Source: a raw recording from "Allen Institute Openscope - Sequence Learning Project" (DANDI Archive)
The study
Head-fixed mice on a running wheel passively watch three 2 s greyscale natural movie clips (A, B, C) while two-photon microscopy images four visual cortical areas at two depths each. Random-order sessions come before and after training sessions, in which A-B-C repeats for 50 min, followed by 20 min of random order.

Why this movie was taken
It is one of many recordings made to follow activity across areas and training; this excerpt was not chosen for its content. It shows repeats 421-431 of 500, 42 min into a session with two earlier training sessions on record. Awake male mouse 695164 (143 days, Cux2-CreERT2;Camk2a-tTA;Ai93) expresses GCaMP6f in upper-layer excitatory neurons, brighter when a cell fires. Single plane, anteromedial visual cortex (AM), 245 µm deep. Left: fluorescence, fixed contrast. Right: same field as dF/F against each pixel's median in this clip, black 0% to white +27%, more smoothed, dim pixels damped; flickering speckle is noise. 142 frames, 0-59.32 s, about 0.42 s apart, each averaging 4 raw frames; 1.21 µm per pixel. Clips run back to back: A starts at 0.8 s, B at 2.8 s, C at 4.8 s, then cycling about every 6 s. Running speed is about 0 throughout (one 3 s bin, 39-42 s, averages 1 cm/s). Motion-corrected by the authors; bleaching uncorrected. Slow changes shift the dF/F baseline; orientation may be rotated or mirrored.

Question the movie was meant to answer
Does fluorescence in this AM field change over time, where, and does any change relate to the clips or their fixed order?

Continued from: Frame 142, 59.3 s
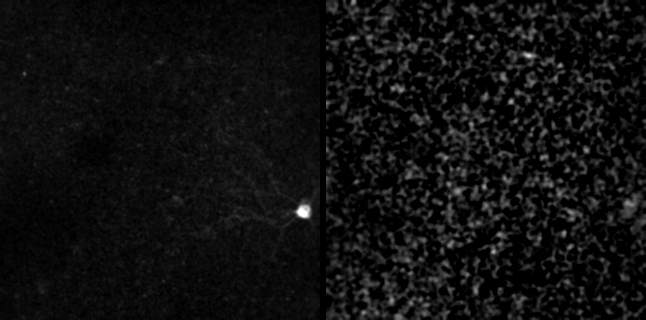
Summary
Upper-layer excitatory neurons in AM integrate visual, cortical and thalamic input. When they spike, calcium enters and brightens GCaMP6f, then is cleared over several tenths of a second. Here a few cells took turns in brief bouts against a mostly silent field (quiet at 0, 17.7–18.5 and 45.9 s); isolated spikes often go undetected in such population imaging [PMC8060029]. The most active soma abuts a very bright, steady neuron. It often fired with a dim soma above it: around 4.6–5.5, 11–12.6, 36.6–37.0, 42.5–42.9, 46.7–47.5, 50.5 and 56.4–57.6 s. Its strongest bouts (42.5–42.9 and 47.5 s) more than doubled its fluorescence and cleared within about 1–2 s. Other cells overlapped loosely at 39–41 s, when the whole field also rose by about 2%, partly within the only bin with any running. Thin processes lit up too. One neurite was active at 8.8–9.3, 23.6–24.4, 30.7, 51.7–52.6, 57.6–58.5 and 59.3 s; a different streak and chain shared one bout at 21–22 s. Slight axial movement may have shaped some weak or one-frame signals.

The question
The movie answers this partly. Fluorescence clearly changes over time, in scattered single somata and thin processes far more than across the field; 42.5 and 47.1 s against 0 s show it best. A link to the clips is not shown. The pair was active around C at 5.0, 11.4, 36.6, 42.5 and 47.1 s, but several of these bouts began in B, before C. It was silent in every frame of the Cs near 17, 23, 29 and 53 s and co-fired outside C at 50.5 and 56.4 s. The abutting cell averaged 7.8% dF/F in C, 7.2% in A and 4.8% in B, a preference for C no stronger than its own trace shows when shifted in time (about 1 in 5 shifts do as well). An effect of order cannot be tested here, because C always follows B; the random-order sessions and many more repeats are needed.

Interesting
1. The pair co-fires more than chance allows (correlation 0.52, against at most 0.29 for time-shifted traces), though each cell also fires alone, the upper one often recovers first (43.3, 48.0, 57.2 s), and it led around 4.2, 10.9 and 40.8 s. This could reflect common input, a connection or a shared network state. In one-minute excerpts of the same field four days earlier and one day later, the two sites are uncorrelated, although at slightly different planes the cells may be missed. I am confident of the co-firing here, not of its cause. Correlating the cells across all repeats, with pupil and running as covariates, would test it; paired recording could test for a connection.

2. The brightest neuron stays near its median throughout, never much above 10%, and is just as bright and steady in the other two excerpts, five days apart. A lasting trait such as heavy indicator load or high resting calcium fits better than a passing state; poor health is possible. A z-stack checking for nuclear filling would help.

3. Processes without a visible parent soma recur. The neurite's strongest bouts all fall in B, but it skipped most Bs and also lit up in C (24, 30.7 s), so tuning to B is only a hint. The streak and chain of 21–22 s, well apart in this plane, brighten together again in both other excerpts, and in the random-order one mostly during grey screen. They are probably branches of one out-of-plane neuron, or of tightly coupled ones, that needs no clip B to fire. Volumetric tracing and clip-aligned averages would test this.

4. A soma among the bright neuron's dendrites and a structure above it lit up one after the other at the same point of B twice (16.0–16.4 and 40.0–40.4 s), but not in the other Bs. This could be occasional recruitment by the clip or coincidence; I am unsure. Counting the sequence across all 500 repeats would decide.

